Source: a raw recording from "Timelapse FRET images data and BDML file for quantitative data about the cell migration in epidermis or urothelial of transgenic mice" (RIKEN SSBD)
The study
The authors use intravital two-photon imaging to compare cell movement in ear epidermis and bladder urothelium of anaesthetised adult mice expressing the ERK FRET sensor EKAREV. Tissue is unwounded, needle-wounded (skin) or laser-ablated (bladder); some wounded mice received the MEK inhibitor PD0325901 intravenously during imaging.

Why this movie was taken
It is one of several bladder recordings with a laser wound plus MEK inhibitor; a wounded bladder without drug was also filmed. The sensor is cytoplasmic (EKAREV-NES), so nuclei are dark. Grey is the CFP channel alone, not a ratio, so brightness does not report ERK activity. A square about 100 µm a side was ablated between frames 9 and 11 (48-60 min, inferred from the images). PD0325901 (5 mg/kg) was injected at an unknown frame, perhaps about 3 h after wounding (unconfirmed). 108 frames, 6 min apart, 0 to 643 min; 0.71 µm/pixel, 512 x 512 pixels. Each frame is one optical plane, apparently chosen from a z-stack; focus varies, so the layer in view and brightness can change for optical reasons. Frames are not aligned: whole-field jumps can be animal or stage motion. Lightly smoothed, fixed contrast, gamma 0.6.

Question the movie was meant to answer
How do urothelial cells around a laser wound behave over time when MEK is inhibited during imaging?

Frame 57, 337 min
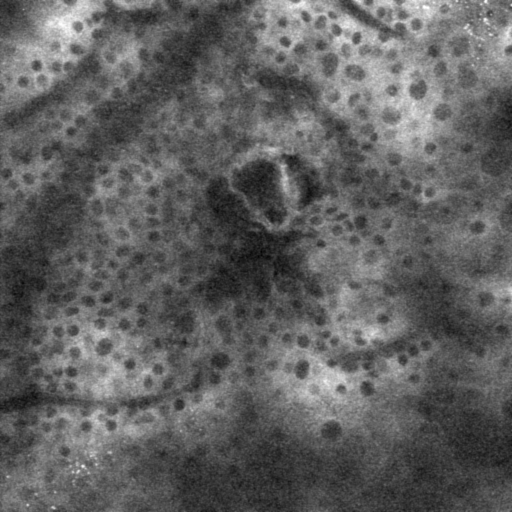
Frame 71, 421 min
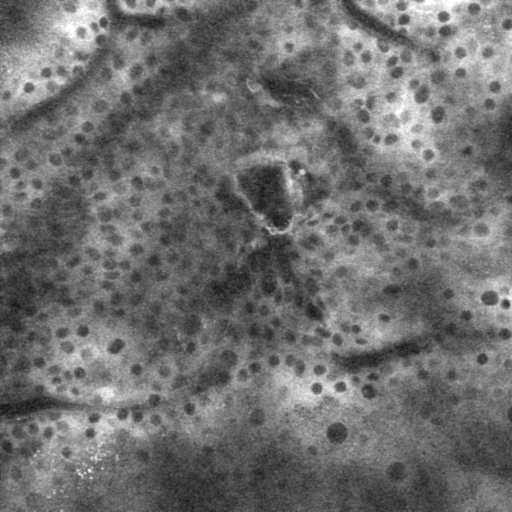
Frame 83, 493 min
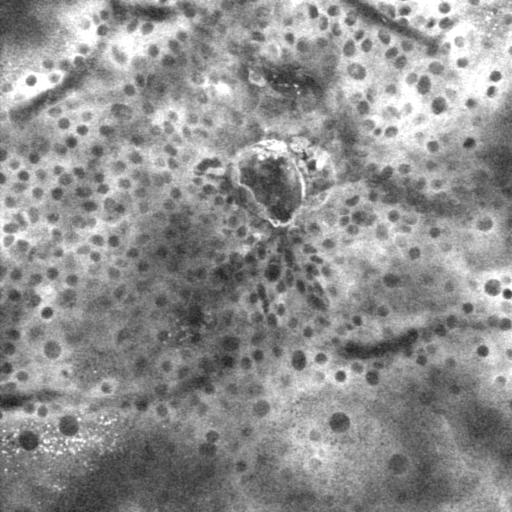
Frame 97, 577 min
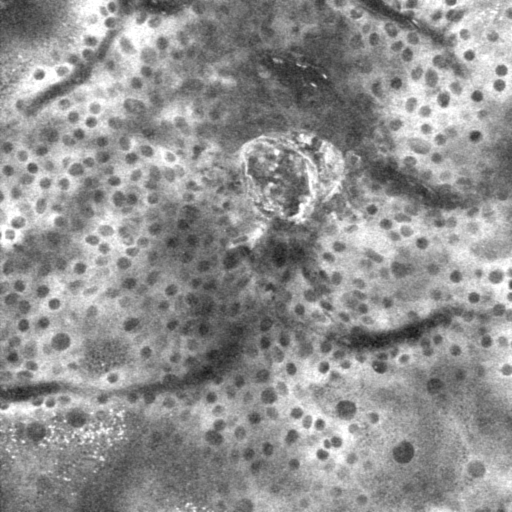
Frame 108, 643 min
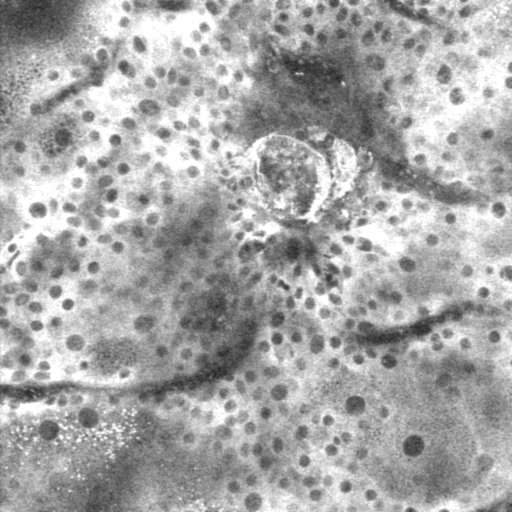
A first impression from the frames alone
Shell chambers gain bright contents in sequence, side chamber before main chamber. Seen: the main void and the fainter side compartment look largely empty for hours. Small bright bodies appear at their upper junction at about 385-421 min, the side chamber fills with bright lobed material by about 439-475 min, and round bodies then become numerous in the main chamber by about 529-577 min, which looks nearly full by 619-643 min. Established: transgenic sensor mice can also express the sensor in leukocytes. Inference: the order resembles cells entering at one site and spreading inward. A slow focal sweep through layered debris could imitate it.

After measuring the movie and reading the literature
Small moving bodies fill a laser-wound cavity late
In one of four bladder wound movies, the two compartments of a dead shell brighten one after the other about six and a half hours or more after the laser, and small bodies in the larger one change position between frames, as arriving immune cells or drifting debris might; what they are is untested.

Not testable here: the identity of the bodies, their path, and whether they are alive. That needs the z-stacks, a leukocyte marker and faster imaging.

The laser leaves a dead, bright-walled shell with a main void and a side compartment, both nearly empty for hours. In this one shell the upper side compartment brightens from about frame 76 (451 min). The main chamber follows, top first from about frame 84 (499 min), then middle and bottom from about 91-97 depending on the normaliser. The reported order is real for its start, by about 45 minutes, although the lower side compartment reaches half-maximum only with the main chamber.

The route is not supported. Beads are visible at the junction at about frames 67-76, but give no clear onset. The cap above the main chamber brightens with the side compartment, and main-chamber bodies first appear along its roof. The right part of the main chamber does not rise.

Each frame is a single selected plane, so a focal sweep could mimic filling. Three measurements argue that it is not the main cause. In 11 of 11 pairs with stable wall and tissue, the main-chamber pattern correlates less than the side chamber, a dead fragment and tissue, and falls below its own noise ceiling (0.42 against 0.75), while side and tissue reach theirs. Loss of pattern follows elapsed time and hardly depends on how well wall or septum match. And at matched planes, main content is higher in 7 of 7 late frames and side content in 6 of 6. The matched main gain is modest (0.34-0.50 against 0.27-0.28); after frame 96 no good match exists, so the final brightest state may be partly optical.

Seen, then: content increases, and the main chamber's contents rearrange relative to its wall, which meets the first reader's test for motion. Untested: that these are cells. The bodies are about 3.8 um wide, small for whole leukocytes, without visible nuclei; about half have a near neighbour in the next frame, and one stays detectable for 15 frames. Late leukocyte arrival is my leading reading at about even odds; debris drifting in fluid is close behind. Side and cap material is almost static, so motion is claimed for the main chamber only.

It did not recur in 3 other movies. The only comparable shell, undrugged, loses its early specks and stays dark to 15 hours; one other movie is too short. With one shell per condition, no drug effect follows.

The probable source paper was not readable; a review describes it as epithelial migration. Neutrophils gathering in wounded mouse mucosa at 6 h is known (PMC9802210). What is left is one unlabelled, unreplicated instance of late filling of a dead shell.

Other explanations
1) Loose debris or apoptotic fragments shifting passively in fluid (exudate, urine), about 35%. For: 3.8 um bodies, no nuclei, lobed and static side/cap material. Against: content rises over hours at matched planes. Debris elsewhere keeps its place by eye, but that is not enclosed in a fluid-filled shell. 2) Mainly focal sweep or better optical quality over static contents, about 10%. For: single chosen planes, visible shifts, field brightening severalfold, vertical walls insensitive to small z changes, and the side chamber correlation governed by wall match. Against: main decorrelates with lag, not with wall match, 11/11 pairs below the noise ceiling, 7/7 and 6/6 plane-matched gains. It probably contributes to the frame 96-97 step. 3) Epithelium growing over or into the shell, about 5%. For: tissue closes round it at the same time; possible for static side material. Against: small bright bodies that rearrange in 6 min do not look like a sheet.

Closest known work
Nearest opened: PMC9802210 (passages read): neutrophils swarm into mouse colonic biopsy wounds at 6 h and, in that system, cross into the lumen. Similar delay and a mucosa; different organ, injury and labelled cells. PMC7372224 (passages read): neutrophils cluster at the core of zebrafish two-photon laser wounds by 20 min; same kind of injury, much faster, identified cells. PMC6387119 (passages read): same sensor field; neutrophils recognisable by segmented nuclei in sensor mice, macrophages autofluorescent, bladder laser wounds under MEK inhibition; no shell filling in those passages. PMC5112504 (passages read): same bladder imaging and drug dose, no wound infiltration in those passages. Left as new: only late, compartment-by-compartment filling of a dead shell, in one shell, cells unidentified.

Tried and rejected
Tracking bodies: frame spacing too long, only nearest-peak persistence reported. Shift-tolerant correlation in other movies: discarded, since a signal-free void gave 0.80 and the main movie's empty period gave 0.56 against 0.62 late; immobility there is by eye. Early high side/tissue ratios, frames 13-30, come from a very dim normaliser. First plane match: every late frame matched frame 73, the last of its pool and near the transition; replaced by pools ending at 70 for side and 82 for main. Fine-scale correlations without a noise ceiling were replaced by a check, because noise alone lowers main to 0.75. Texture measures in main gave no 4-SD onset because dim early frames were noisy. Single entry at the junction: not supported.

